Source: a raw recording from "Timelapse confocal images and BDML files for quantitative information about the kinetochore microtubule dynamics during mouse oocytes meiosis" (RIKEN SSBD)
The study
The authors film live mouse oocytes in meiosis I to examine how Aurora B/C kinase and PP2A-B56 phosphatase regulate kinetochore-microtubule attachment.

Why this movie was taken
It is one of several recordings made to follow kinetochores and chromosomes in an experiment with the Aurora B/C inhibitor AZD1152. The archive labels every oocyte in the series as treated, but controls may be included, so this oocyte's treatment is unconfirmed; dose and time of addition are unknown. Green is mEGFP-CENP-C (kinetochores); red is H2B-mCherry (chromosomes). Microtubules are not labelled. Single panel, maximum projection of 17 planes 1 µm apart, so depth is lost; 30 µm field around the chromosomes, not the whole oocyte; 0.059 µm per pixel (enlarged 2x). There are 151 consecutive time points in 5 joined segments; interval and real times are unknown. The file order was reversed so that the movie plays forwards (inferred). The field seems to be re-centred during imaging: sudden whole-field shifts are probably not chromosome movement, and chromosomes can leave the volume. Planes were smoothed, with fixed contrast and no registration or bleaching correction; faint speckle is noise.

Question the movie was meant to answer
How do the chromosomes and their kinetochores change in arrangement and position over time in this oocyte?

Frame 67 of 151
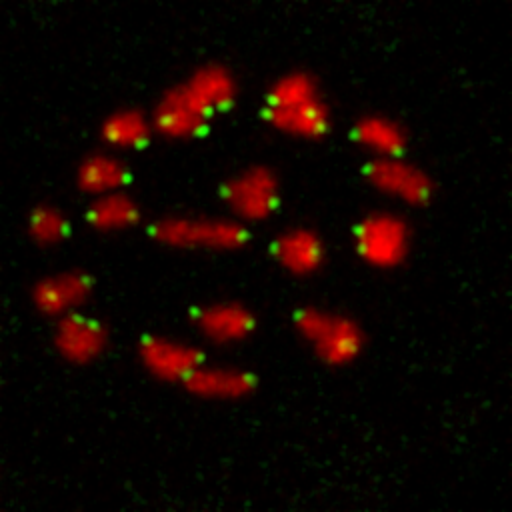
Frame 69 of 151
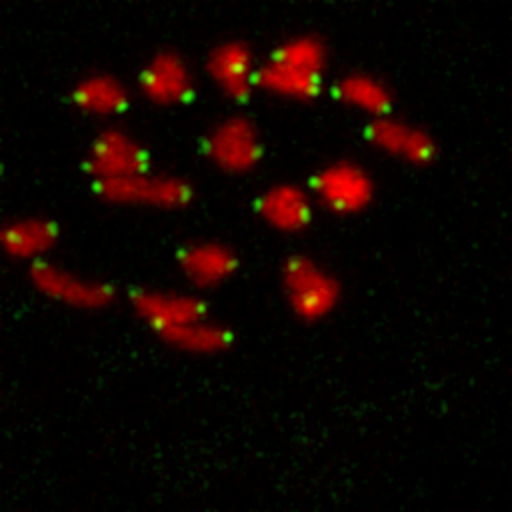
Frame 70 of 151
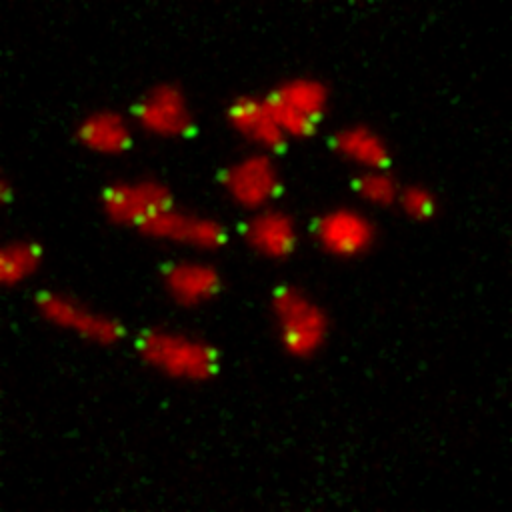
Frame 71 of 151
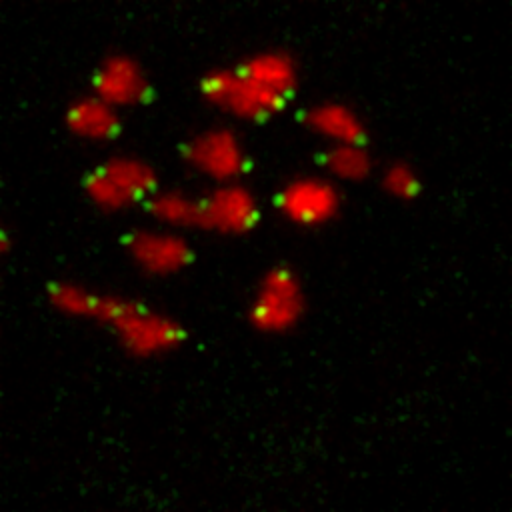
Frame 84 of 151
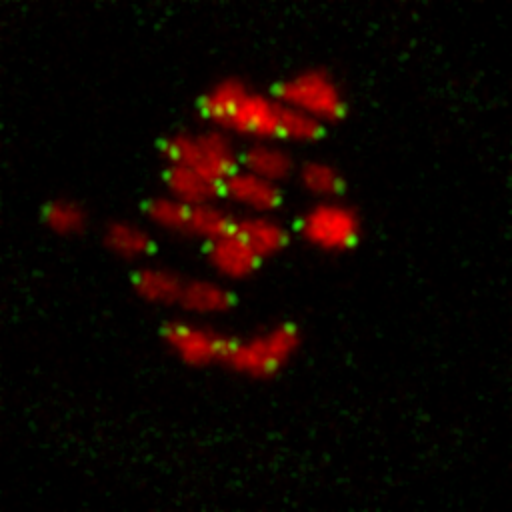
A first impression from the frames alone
A bivalent is stretched across the spindle axis, hinting at a third pulling site. Seen: at frame 73 this bivalent's two CENP-C foci are about 3.8 µm apart with elongated chromatin, but their line lies roughly 50° away from the axis shared by most neighbours. At frame 84 a lower bivalent is again tilted against the common direction. Earlier notes read the turning as loss of attachment, but a released bivalent should be compact, not stretched. Established: mouse oocyte spindles form from many microtubule-organising centres that sort gradually into two poles. Inference: one kinetochore may be pulled toward a minor, unsorted pole. A lateral contact plus arm ejection could also give an oblique stretch.

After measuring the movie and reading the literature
Stretched chromosome pairs briefly point off spindle axis
In a maturing mouse egg one paired chromosome was truly stretched about 50 degrees out of line for three frames while swinging back and forth, and similar brief cases in two of three other eggs suggest a passing state of attachment rather than a hidden third pulling site, although the fibres that pull were not labelled.

The tests that would settle the cause - 3D angles, pole position and microtubules - cannot be run on these projections. What can be settled is whether the stretch is real and how often it occurs.

In meiosis I each bivalent should be pulled by its kinetochores towards opposite poles, so a stretched one normally lies along the spindle axis. At frame 73 one bivalent did not: its kinetochores were 3.76 µm apart, 52° from the neighbours' axis, with similar values at frames 72 and 74. Projection can only shorten a distance, so the stretch is real; isolated pairs early in this oocyte have a projected median of 1.23 µm. The angle is a projected one. Only 3 of 138 stretched pair-frames are more than 28° off, all this bivalent; a looser quality cut gives 7 of 160. At frame 84 it was tilted but only 2.3 µm long.

The same bivalent was stretched near the axis at 66-68, shortened while turning, was stretched obliquely at 72-74 with its kinetochores apparently exchanged, shortened to 2.1 µm while turning back, and was stretched on axis again at 80-82. So the compact state that the first reader thought was missing does occur, between stretched states. This fits repeated change of attachment (inferred). Frequent re-orientation without tension is already described in mouse oocytes (PMC6063951); the measured oblique stretch is what this adds, unless the unread source paper shows it.

It is not unique. An edge bivalent in L9 was stretched to 2.9-4.2 µm and tilted 31-41° for eight frames. L1 had two, one near the projected centre at 61-64 and one at the left side at 55-59. L5 had none that survived viewing. That makes four bivalents in 3 of 4 oocytes, treatment unknown.

A third pole is possible but not needed. One end of this bivalent's line meets the axis at 11-14 µm, about where an ordinary pole should lie, and the tilt lasted three frames. Against the ordinary reading, the other kinetochore points outward rather than to the far pole, the bowing of the chromatin is the same on and off axis, and neighbours here show no net barrel-like curvature. My first idea, that the spindle edge explains it, is not enough: edge pairs are off axis in 3 of 43 and 8 of 19 pair-frames here and in L9, one bivalent each, but in 0 of 102 in L5 and L1.

Conclusion: a real, brief, oblique stretch within a swinging sequence, recurring in other oocytes; most likely a passing state of unsettled attachment (about 50%), with a minor third pole at about 15%. PMC12457643 links incorrect attachment to the outer spindle, which could apply to the edge cases only.

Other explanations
1. Minor, unsorted third pole or MTOC pulling one kinetochore (first reader): about 15%. For: real oblique stretch; gradual MTOC sorting is established; not excluded by any measurement. Against: one line cannot locate a pole; no second stretched bivalent in this movie points to a common spot under the strict cut; the state lasts 3 frames and returns to axis.
2. Curved spindle outline alone: about 10%. For: edge pairs tilt inward in 31 of 43, 40 of 55, 18 of 19 and 28 of 47 pair-frames in main, L5, L9, L1 (not independent). Against: the tilts are mostly small; the position-angle slope here is 0.00 deg/µm² (CI -0.13 to 0.10) and is positive in L1; the same bivalent at the same place is near axis at 66-68 and 80-82.
3. Lateral contact plus arm ejection only: about 15%. For: outward bowing. Against: the bowing is equal on axis. Not separable without microtubules.
4. Early spindle still turning, with the bivalent lagging behind the new axis: about 7%. For: L1 cases occur as the axis forms. Against here: the neighbours' axis holds at 16-20° through 70-74.
5. Projection, pairing or processing artefact: about 3% for 72-74. Projection cannot lengthen a pair, the body is isolated with two foci, and the state is continuous over frames. Projection can change the apparent angle and the apparent central or edge position.

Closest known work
PMC6063951 (opened, passages): nearest. Mouse oocyte meiosis I bivalents re-orient frequently, with no apparent tension during re-orientation (citing Kitajima 2011); dominant-negative Aurora C blocks re-orientation of an asymmetric bivalent. Same: turning with shorter span. Left as new: the measured oblique, stretched intermediate, not described in the passages read.
PMC12457643 (opened, passages): merotelic attachment prefers the outer spindle region, in controls too; CEP192 MTOCs are progressively enriched at the poles. Same: peripheral bivalents. Differs: no off-axis stretch angle in the passages read; one of our cases is central in projection.
PMC5797964 (opened, passages): outside-in assembly leaves chromosomes misaligned; no single-bivalent angles in the passages read.
PMC4501430 (abstract only): MTOCs fragment and regroup into two poles.
Kitajima 2011 and Yoshida 2015: not available, not opened.

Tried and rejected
My first reading, that the tilt is a matter of spindle edge geometry, was weakened by the edge count (0 of 102 edge pair-frames in L5 and L1) and by a central case in L1 that I had first passed over as an uninspected single-frame hit. Common-spot test for a third pole: too few off-axis bivalents at one time to run. Barrel regression: null here, negative in L5 and in L9 (negative in L9 also without its tilted bivalent), positive in L1. Bowing as a sign of lateral contact: same on and off axis; values at frames 75, 76, 84, 85 discarded for merged segmentation. Drift-corrected kinetochore paths: few spots matched (scores about 6-11 of 35-40), so 'which kinetochore moved' is not claimed. L5 hits at 95 and 115: viewed, probable mispairing. 3D angle, pole imaging, microtubules and treatment comparison: cannot be run on these files.

